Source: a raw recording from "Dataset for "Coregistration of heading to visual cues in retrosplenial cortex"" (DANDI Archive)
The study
The authors ask how posterior dysgranular retrosplenial cortex aligns the sense of heading with visual landmarks. Awake mice are head-fixed under a two-photon microscope inside a round, air-floated chamber with visual cues on its wall; across the collection, heading is changed by a motor, by the mouse's paws, or by turning the mouse.

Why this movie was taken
It is one of many recordings, not chosen for what it shows. A motor turns the chamber (wall and floor) around female mouse SKKS126; this is from the first rotation block, lit according to the protocol. Excitatory neurons express GCaMP6s (Slc17a7-Cre transgenic; brighter when calcium rises from firing). One grey fluorescence panel, cell-body recording, 1.63 µm per pixel (about 780 µm across). 150 frames, 0.4 s apart, 0 to 59.6 s, assuming 10 raw frames/s as in the paper (the file states about 20). Heading starts at 273° and increases about 20° per second; full turns end at 17.5, 35.2 and 52.2 s. Cue positions are not recorded. Four raw frames are averaged per frame, the field is cropped, lightly smoothed and shown at fixed contrast; sideways motion is corrected, focus shifts remain. The picture may be rotated or mirrored.

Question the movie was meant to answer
Does the activity of individual neurons vary with heading relative to the chamber, and is any such pattern repeated from turn to turn?

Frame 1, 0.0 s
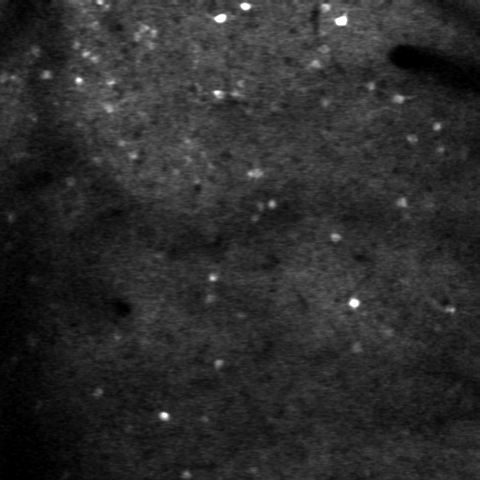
This is a patch of dysgranular retrosplenial cortex in an awake mouse, where excitatory neurons sit in a felt of axons and dendrites fed by blood vessels. From other work, this area receives visual cortical input and head-direction signals from the anterior thalamus and postsubiculum, so its neurons can tie landmarks to the sense of heading. Here the head is fixed while the wall and floor turn, so the vestibular organs should report no head rotation; any heading pattern would have to come from visual landmarks, or from the floor moving under the paws and the mouse's own movements. Spikes let calcium in and GCaMP6s brightens, but the signal takes a second or so to fade, which at 20° per second smears and delays tuning by tens of degrees.

At 273°, a few dozen scattered cell bodies stand out, a handful very strongly, above a diffuse neuropil glow; most neurons are probably too quiet to separate from it. The thick unlabelled channel that ends bluntly is probably a blood vessel, and the broad dim zones may be shadows of vessels above. One frame cannot distinguish cells firing now from cells with high resting calcium or much indicator; cells that dim and brighten again at matching headings over successive turns would be the informative ones.

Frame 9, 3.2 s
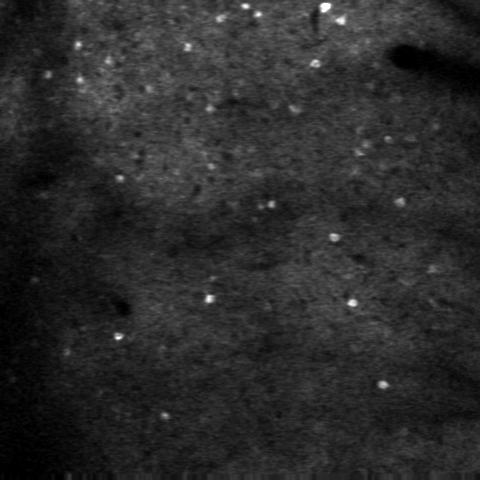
The active set of neurons turns over as the chamber carries heading from 273° to about 340°, while the neuropil glow changes little, so firing is passing between sparse cells and not rising across the whole population. Several of the brightest cells at the start fade over one to three seconds, as expected when firing slows and GCaMP6s releases calcium; their signal was therefore partly recent activity, not just high resting calcium. One of them, a very bright neuron near the upper border, holds until about 320° and then fades.

Other neurons join at different times: one beside the short, thin vessel by 1.2 s, and several scattered cells between 2.0 and 3.2 s. One is already bright at 1.2 s and mostly faded by 2.8 s, a brief response. The fine unlabelled texture changes slightly near 1.2 s, so a small tissue shift may help the onsets at that moment. Two neurons about 35 µm apart swap later, one dimming before the other brightens, which a shared focus shift would not easily explain. A few cells stay steady.

This staggered order would fit cells preferring different headings, but movement, arousal or chance firing could produce it too. Only repeats at matching headings can separate these.

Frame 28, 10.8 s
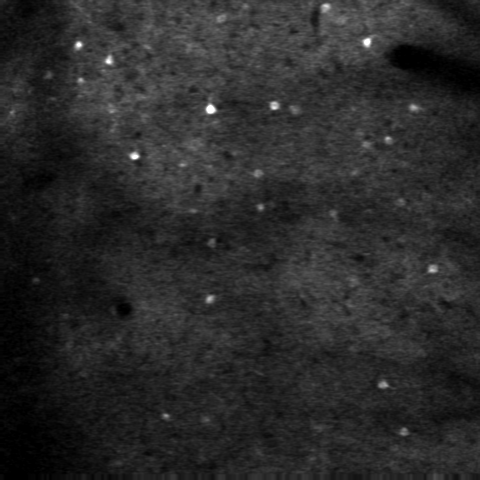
Calcium activity moves to a different set of neurons as heading passes through 0° to about 135°, while the neuropil glow stays much the same. Two left-hand neurons brighten strongly by 5.6 s (about 28°) and are still bright at 10.8 s. That spans roughly 100° and outlasts GCaMP6s decay, so they probably fired repeatedly; a heading preference would have to be broad. Several neurons active at 3.2 s fade by 7 to 8 s, and others brighten only between 9.6 and 10.8 s, including one beside the blunt end of the thick vessel.

Two cells about 17 µm apart also dissociate: the brighter one fades away while its dim neighbour remains, so nearby neurons need not share input or firing pattern. Other cells fit single-heading tuning poorly: an upper-left neuron fades by 5.6 s, then returns at 7.2 s, well before the turn is complete. Arousal or movement could contribute to this. With no heading yet revisited, tuning remains untested.

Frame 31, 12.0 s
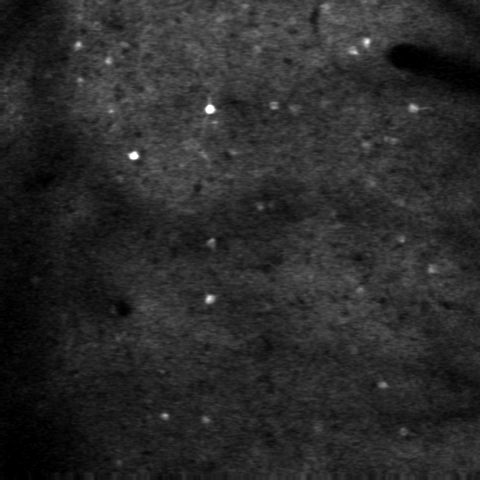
Several neurons that became active between 9 and 11 s fall quiet as heading moves from about 135° to 160°. Each dims over a second or more from its own peak, the first from about 9.6 s and the cell at the thick vessel's blunt end from 10.8 s, as GCaMP6s does once firing slows. The fine unlabelled texture stays as constant as in undisturbed stretches, so the tissue has not shifted abruptly and the dimming can mostly be read as declining firing. Thin processes, probably dendrites, are visible beside the brightest neuron and from a cell below the thick vessel, and one fading cell body breaks into two small spots; slight depth drift may contribute to these.

Against that dimming, a neuron about 25 to 30 µm from the cell at the vessel's blunt end brightens steadily from 11.2 s while that cell dims. Opposite changes in a stable plane fit GCaMP6s rising with new firing in one cell as its neighbour stops. The two strong left-hand neurons stay bright, extending their active span to roughly 130° and making narrow heading tuning less likely.

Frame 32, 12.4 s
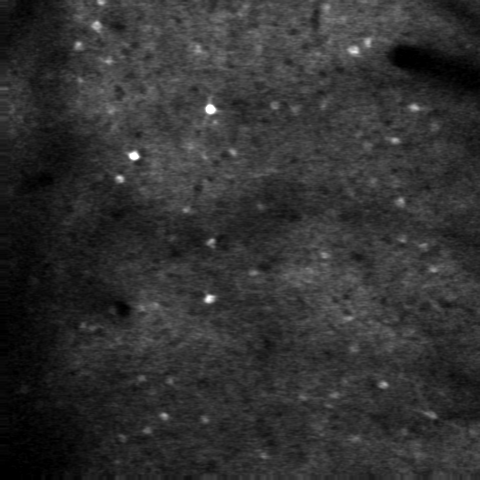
The tissue probably moves abruptly, bringing other neurons into focus, so this interval does not show a population firing together. Around twenty faint to moderately bright cell bodies appear across the patch within 0.4 s, from the upper left to the lower right, while almost none fade and heading advances only about 8°. Small unlabelled spots, probably vessel cross-sections or cells without indicator, also emerge, and calcium cannot create those. An elongated cell with a process appears at lower right, and a left-hand cell, dark until now, emerges about 43 µm from the lower of the two strong left-hand neurons. A brief movement by the mouse is the likely cause, and any arousal-linked firing would be mixed in.

The strongest neurons persist, so they probably span both planes. Near the vessel's blunt end, one neuron keeps brightening as its neighbour dims. That continues the earlier trend, but depth could now account for this step. Responses here should carry little weight for heading tuning.

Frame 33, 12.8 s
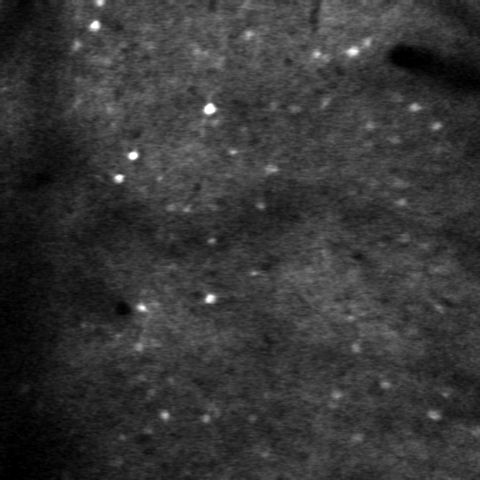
The tissue probably shifts in depth again as heading advances from about 168° to 176°, so most of this change is a new slice of neurons and not a new firing pattern. Gains and losses are mixed within 0.4 s. Several cell bodies emerge, including one beyond the neuron still bright near the thick vessel's end, while others fade in the centre and right. Many small unlabelled spots at upper left disappear, and the elongated lower-right cell becomes a rounder, brighter cell body with its process lost, as if the plane now cuts its soma. Calcium cannot do either.

The neuron beside the round unlabelled profile, probably a vessel in cross-section, brightens sharply. GCaMP6s could begin rising this fast after a burst, but a faint process and another cell appear below it at once, so focus probably contributes. The strongest neurons persist. Two abrupt changes in succession suggest continuing brain motion, so this stretch remains weak evidence for heading tuning.

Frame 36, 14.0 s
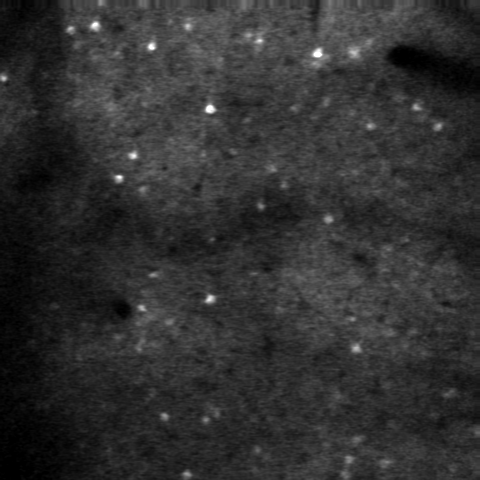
The brain probably keeps moving as heading goes from about 176° to 201°, so much of this turnover again comes from a change of plane. By 13.2 s the persisting cell bodies are stretched in one direction, as if the tissue moved within the averaging window, and the diffuse glow rises briefly across the whole field, by about two fifths in the lower part. A rise that includes the unlabelled vessel points to motion or depth more than to firing. The cell bodies then sharpen alongside new neurons at upper left and along the lower border. The rounded lower-right cell body vanishes within 0.4 s, too fast for GCaMP6s decay alone.

Within this, some changes are gradual enough to include real firing. Near the thick vessel, the neuron that was rising earlier now dims, while one about 60 µm farther from the vessel brightens through 14.0 s. Together with the first cell's fading, this fits successive firing of three nearby neurons, perhaps at different headings, although depth change could mimic it. Of the two strong left-hand neurons, the lower weakens, from lower calcium, defocus or both, while the upper stays as bright. Only a later turn in a stable plane can decide.

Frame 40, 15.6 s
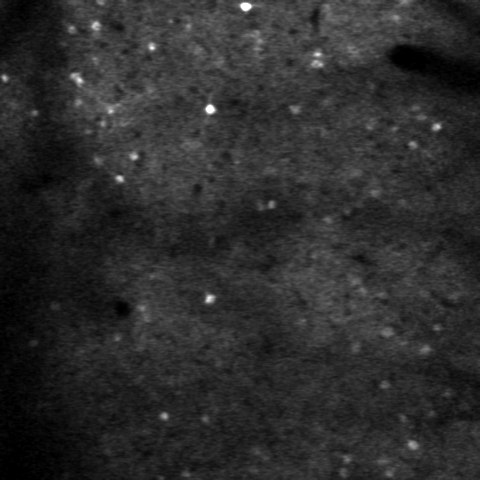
Neurons across the patch exchange gradually as heading goes from about 201° to 234°, probably through a mix of changing firing and continued tissue motion. Cells near the centre, in the lower right and beside the round vessel profile dim over about a second, a pace that fits GCaMP6s decay. In one pair about 19 µm apart, a neuron emerges at 14.4 s and outlasts its fading neighbour, which suggests separate firing.

Depth still confounds this. The bright neuron 60 µm along from the thick vessel shrinks sharply between 15.2 and 15.6 s as a ring-like cell body appears just below it, and a thin process sharpens at upper left. This is too fast for decay alone and weakens the idea of successive firing. The very bright neuron at the upper border may only have re-entered the field.

The bright left-hand pair remains visible, so its signal now spans about 200° of heading, making sharp heading tuning unlikely.

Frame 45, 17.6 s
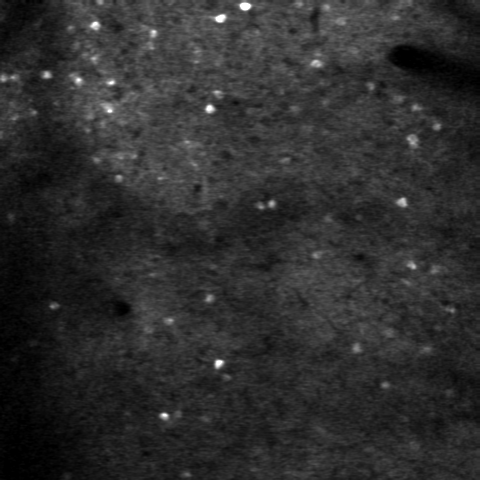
Several neurons start firing as the chamber completes its first turn, each on its own schedule, while others quieten. A lower central neuron appears at 16.4 s (about 251°), brightens sharply by 16.8 s and stays bright, while a cell about 25 µm away stays dim. Neurons at the upper border and right of centre brighten more gradually through 17.6 s (about 275°). This progressive, staggered pace fits GCaMP6s rising with separate bursts better than one shared focus jump, and the unlabelled texture shows no sudden step. The cell near the round vessel profile and one at lower right dim over a second or more, as calcium decay would produce.

The starting heading has now returned, and part of the starting pattern returns with it. The neuron near the upper border that was very bright from 273° in the first two seconds, and silent just before, brightens again from 16.8 s (about 258°) and is as bright as before by 17.6 s. Some upper-left and right-hand cells visible in the first second also reappear. These are matched neurons near a matched heading, so they are first candidate repeats. Two visits, with slow depth drift possible, cannot establish tuning.

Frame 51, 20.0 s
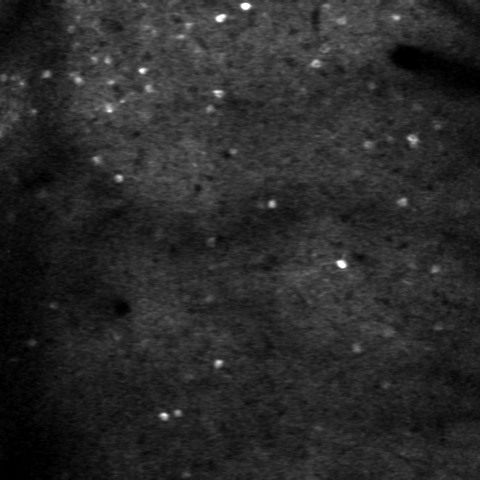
A neuron right of centre, beside a small unlabelled profile, starts firing as the second turn carries heading from about 275° to 326°. It emerges at 19.2 s (about 310°) and brightens through 20.0 s while most neighbours stay the same or dim, so a calcium rise explains this better than a focus shift. Left of it and higher up, one neuron dims from 17.6 s as another about 28 µm away brightens by 18.8 s, another sign that nearby cells fire separately. In the central close pair, one cell fades and the other persists.

Toward the right, two cells, one with a thin process, emerge together by 18.4 s as a neighbour brightens, and the upper-left cells reshuffle; slow depth drift may contribute, but no abrupt shift accompanies this.

The neuron near the upper border stays very bright throughout, as it did over these headings in the first turn. By 18.8 s (about 301°) a faint cell appears below the short thin vessel; it had flickered to a similar level near 299° in the first turn. It is not the cell that joined beside that vessel then, which lies about 67 µm away. Both are matched repeats, but two visits would still not establish tuning.

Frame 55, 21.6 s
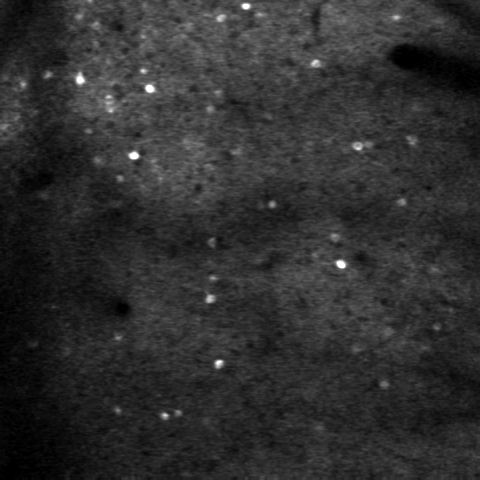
Separate neurons start firing strongly, one after another, as the second turn carries heading from about 326° to 356°. At upper left, a faint cell brightens sharply by 20.4 s (about 335°), and a second, about 115 µm away, builds up by 20.8 s; both stay bright. A third, lower down, is barely visible at 21.2 s and very bright by 21.6 s. Nearby cells hold steady or dim, so bursts raising GCaMP6s calcium explain this better than a shared focus shift. Right of centre, one of two cells about 19 µm apart brightens as a ring, probably because the indicator is kept out of its nucleus.

Meanwhile, a cell about 31 µm from the first riser fades over a second or more, and the neuron near the upper border dims from 20.4 s, as calcium decay would produce; in the first turn it dimmed over much the same headings. Small unlabelled spots and a splitting cell at upper left suggest slight depth drift there.

The first turn passed these headings at about 2.5 to 3.9 s. The third riser is the lower of the two strong left-hand neurons of that turn, which was already rising slowly near 350° and brightened sharply near 31°. Its return within a few tens of degrees is a candidate repeat; the first riser showed no comparable burst then.

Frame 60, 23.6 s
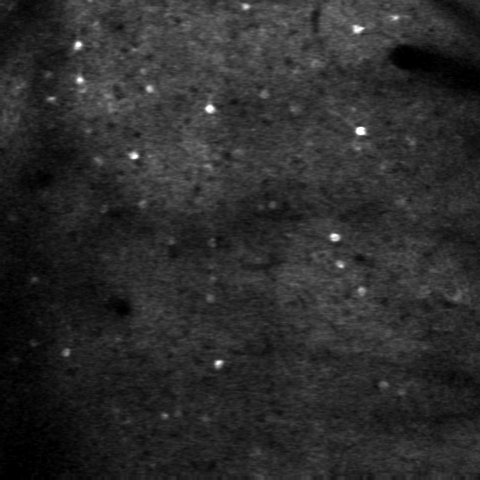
Firing passes to another sparse group as the second turn carries heading from about 356° to 35°, again in sequence. An upper-central neuron goes from faint to very bright by 22.4 s (about 8°). Right of centre, a dim cell above the ring-like one shows its own ring at 22.4 s and fills in strongly by 22.8 s (about 16°), with a thin process, probably a dendrite, running from it. A third, beyond the thick vessel's blunt end, brightens sharply at 23.2 s (about 24°).

The ring-like neighbour, about 25 µm away, dims meanwhile. In another pair about 45 µm apart, one cell brightens while the other fades over about a second. These opposite, sustained changes fit separate bursts and GCaMP6s decay. Small unlabelled spots and faint processes that emerge at 22.8 to 23.2 s suggest slight depth drift, which may add to some steps.

The first turn passed these headings at about 3.9 to 5.9 s, and two of these neurons were active then. The upper-central one, the upper of the two strong left-hand neurons, had brightened near 31°, and the cell beyond the vessel had risen from about 350° to a peak near 40°. These matched returns are candidate repeats. The cell above the ring stayed weak in the first turn, so not every response recurs.

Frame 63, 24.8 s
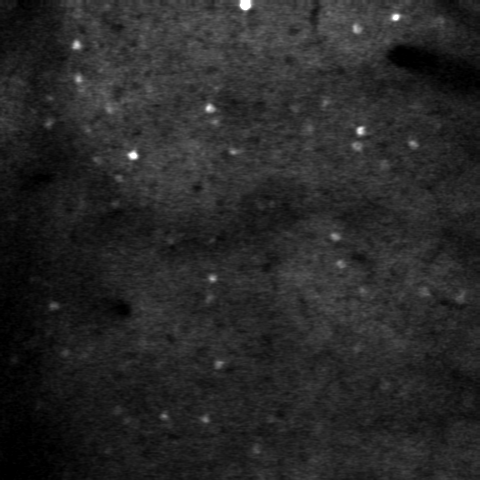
Firing passes on again as the second turn carries heading from about 35° to 60°, but an abrupt tissue shift at 24.8 s probably blurs the handover. The neuron at the upper border brightens in steps, becoming very bright by 24.8 s without moving further into the field, so a calcium rise probably contributes. Beyond the thick vessel's blunt end, the neuron that brightened at 23.2 s fades over about a second, a brief response. One about 60 µm from it, nearer the vessel, brightens by 24.8 s. A lower central cell builds steadily from 24.0 s.

In the 25 µm pair right of centre, the upper cell weakens as its ring-like neighbour becomes clearer again. If that is renewed firing, the neighbour's two responses this turn, near 356° and 60°, fit one narrow heading preference poorly. However, many cells dim together, small unlabelled spots vanish, and two left-hand cells appear within 0.4 s at 24.8 s, so the plane has shifted at the end of this interval. The diffuse glow also falls by about a tenth across the field. A change that broad could come from depth or from less activity in the neuropil, so it cannot be read as falling activity alone.

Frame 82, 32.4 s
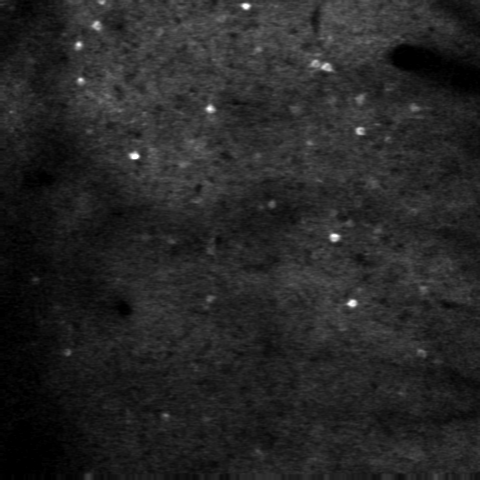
Firing continues to pass between sparse neurons as the second turn goes from about 60° to 216°. Two well-separated cells, one beside the 25 µm ring-like pair and one near the upper-border neuron, brighten by 27.2 s (about 109°), peak near 28 to 29.6 s and fade over the next few seconds. A lower-right neuron absent at 27.2 s is very bright by 28.8 s and stays so, while one above it builds from 30.0 s (about 165°). The diffuse glow stays about a fifth lower than early in this turn, but these sustained, staggered courses favour separate firing over a shared focus shift.

The first two cells also brightened together near 100 to 115° in the first turn, so this is a matched repeat in both. Each had a second response near 300° in both turns, roughly half a turn away. From other work, dysgranular retrosplenial cortex contains bidirectional cells with two opposite preferred directions (PMC6055052); these two might be similar, but that is a guess.

Other cells do not repeat so simply. The lower-right neuron was bright near 273 to 340° in the first turn, and the lower left-hand neuron, which dimmed by 28.8 s, brightens again near 170 to 190°. The pair's upper cell brightens again at 30.0 and 32.4 s. Near the thick vessel, one neuron dims as another about 19 µm away brightens; the second was silent in the first turn.

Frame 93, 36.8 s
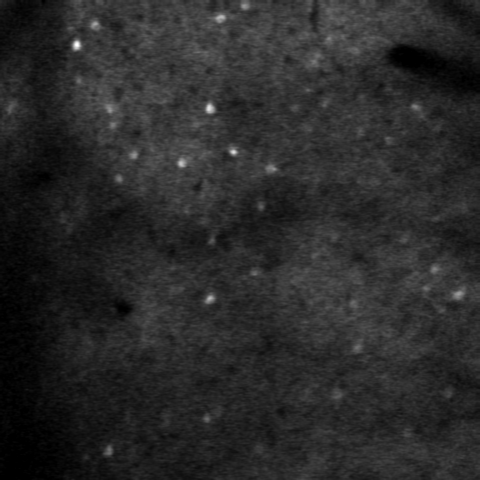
Firing keeps moving between sparse neurons as the second turn ends and the third reaches about 306°. Two strongly active right-of-centre cells and one at left dim over several seconds, fitting declining firing plus GCaMP6s decay. A cell farther right is brighter by 33.2 s (about 233°), then fades within about two seconds, a brief response. A central neuron strengthens in bursts from 34.0 s (about 249°) to a peak at 35.6 s (about 281°). It is not the lower central neuron that rose near 251° in the first turn: that cell lies about 104 µm away and stays silent as the same heading returns. An apparent match by heading alone would therefore be misleading, and the lower central neuron's first rise is not repeated here.

By 36.8 s the tissue has moved again, in the largest abrupt change so far: cell bodies look stretched, fine unlabelled spots smooth away, several cells emerge together, and the diffuse glow jumps by about a quarter in the lower field. An upper-left neuron and the one still bright near the thick vessel disappear within 0.8 s, too fast for decay alone, so this last turnover is poor evidence for heading responses.

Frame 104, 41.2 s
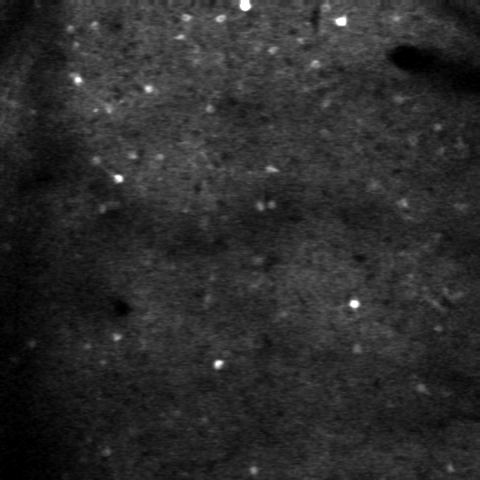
Firing passes in sequence to another sparse group as the third turn carries heading from about 306° to 39°. The neuron near the upper border brightens by 37.2 s (about 314°) and fades after 38.4 s, as it did over similar headings in the first two turns. A lower central neuron and one beside the short thin vessel are strong by 38.4 s (about 340°), and a lower-right neuron jumps from faint to very bright by 40.8 s. The lower of the two strong left-hand neurons, dim since the last turn, peaks at 39.2 s (about 356°) and fades within about a second and a half. It became strong near 31° in the first turn and 356° in the second, so the onset recurs within a few tens of degrees in three successive passes, although this response is far shorter.

Its neighbour about 43 µm away brightens by 37.2 s and stays bright, with a thin process, probably a dendrite. That cell also emerged with the tissue shifts near 12.4 and 25.2 s, at quite different headings, so depth probably explains much of its appearance.

The cell at the very upper edge is already very bright by about 324°, whereas last turn it became brightest near 60°, so narrow tuning is unlikely. The plane has settled by about 38 s but differs from most of the second turn, so absence of earlier cells is weak evidence against tuning.

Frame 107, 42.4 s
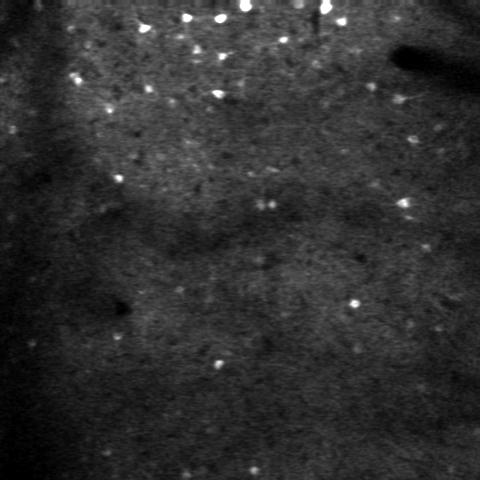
About a dozen neurons, most in the upper part of the patch, brighten together as heading goes from about 39° to 65°, probably a shared burst of recruitment with some slow depth drift. They emerge or strengthen over 41.6 to 42.4 s, several going from near darkness to very bright. The diffuse glow among them rises by about a tenth at 42.4 s, much more than lower in the field, which would fit activity in the local axons and dendrites. The fine unlabelled texture changes no more than in quiet stretches, so an abrupt focus jump is unlikely. Landmark drive, arousal or movement could each recruit these cells together, and behaviour was not recorded.

Drift is still possible. Small unlabelled spots sharpen among the upper cells, several dim left-hand cell bodies fade, and the lower-right processes weaken. A thin process also appears from a cell below the thick vessel, as at 12.0 s (about 158°).

The neuron near the upper border brightens again among them from 41.6 s, only a few seconds after its response near 320°. In the earlier turns its second response came nearer 100 to 150°, so its two preferences, if real, are broad. The strong left-hand, lower central and lower-right neurons persist.

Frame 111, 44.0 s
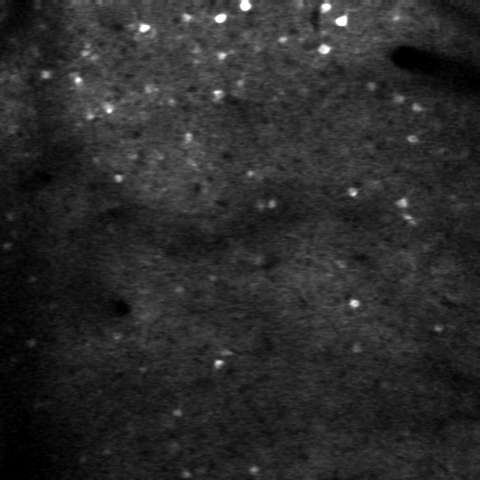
Two well-separated neurons probably begin firing in close succession as heading goes from about 65° to 101°, while several others dim. One below the short thin vessel emerges by 42.8 s (about 74°) and becomes very bright by 43.6 s. The other, about 80 µm from a close pair right of centre, is faint at 43.6 s (about 92°) and clear by 44.0 s. Neither is one of the two cells that brightened near 110° last turn. The first brightened weakly near 300° in both earlier turns, about half a turn from here, and the second stayed dark in both. New responses at this heading therefore do not amount to a repeat, although the plane has changed since the second turn and could hide or reveal cells.

In the close pair, cells about 25 µm apart at far right, the upper cell weakens as its lower neighbour, an elongated cell, becomes clearer. This is a different pair from the ring-like one seen last turn, which is now dark. The unlabelled texture is steady, so separate calcium changes explain this more simply than a focus shift. The upper neurons recruited just before dim over a second or so, at the pace of GCaMP6s decay, as expected after a brief burst.

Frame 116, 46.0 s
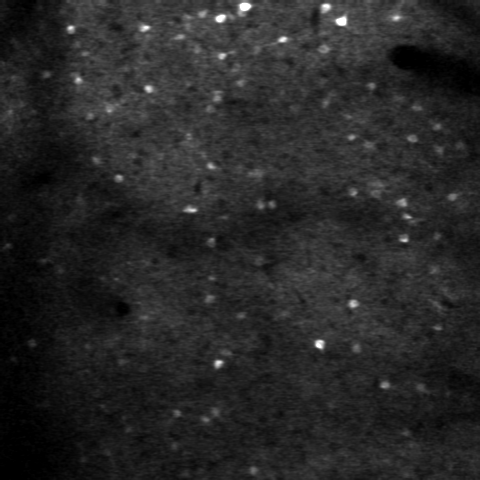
A lower neuron right of centre starts firing strongly as the third turn goes from about 101° to 143°. It is invisible at 44.0 s, faint at 44.4 s (about 109°), very bright by 45.2 s (about 126°) and stays bright. It lay dark over these headings in both earlier turns; the lower-right cell that rose here last turn is another neuron, about 86 µm away, still bright from its own earlier onset. The tissue plane differs from those passes, so the missing responses could be depth or unreliable firing. At upper left, a neuron brightens abruptly only at 46.0 s, probably from a separate burst.

Two neurons left of centre also appear together at 44.8 s, one flattened, as dim cells emerge at right and thin processes at lower right. The unlabelled texture is among the steadiest of the movie, so shared firing is more likely here than a sudden shift, though slow drift may add to it. An upper cell gains a process by 46.0 s.

The neuron below the short thin vessel dims steadily from 44.4 s, and the one 80 µm from the close pair at right is fading by 46.0 s. The neuron near the upper border stays very bright, within the range of its second response last turn.

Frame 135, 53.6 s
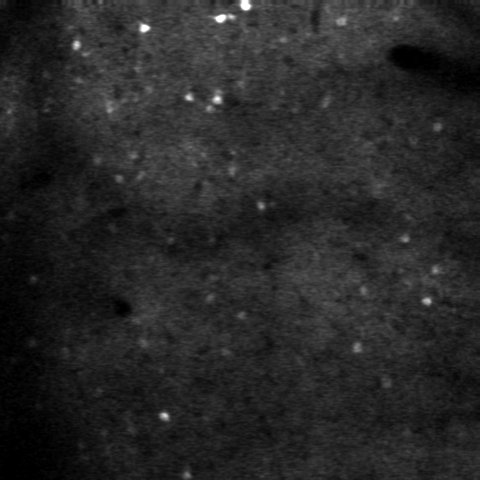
The active set of neurons thins as the third turn carries heading from about 143° to 273° and on to about 305°, while firing still passes between single cells. Most right-hand neurons and the strong lower one right of centre fade by 49.6 s (about 218°), mostly at a pace that fits GCaMP6s decay.

At upper left, one neuron is very bright from 48.4 to 51.2 s (about 193 to 253°), then fades. Two others about 45 µm apart begin in turn, one by 51.2 s and its neighbour by 52.4 s (about 279°), so they probably burst separately. A cell farther left peaks near 47 s and again near 50.4 s. In the central close pair, brightness shifts from one cell to the other by 53.6 s. The tissue probably drifts in depth from about 50 s and snaps back near 52.8 s, so cells that appear only between those times are weaker evidence.

The neuron near the upper border, faded by about 50 s, rises again to very bright by 53.6 s (about 305°), its fourth return near this heading; the shift at 52.8 s could sharpen it. A lower left-of-centre cell, bright here in the first two turns but silent in this part of the second-to-third turn crossing, returns from 52.4 s. It is about 120 µm from the lower central neuron, which has gone dark and does not repeat its first rise near 251°.

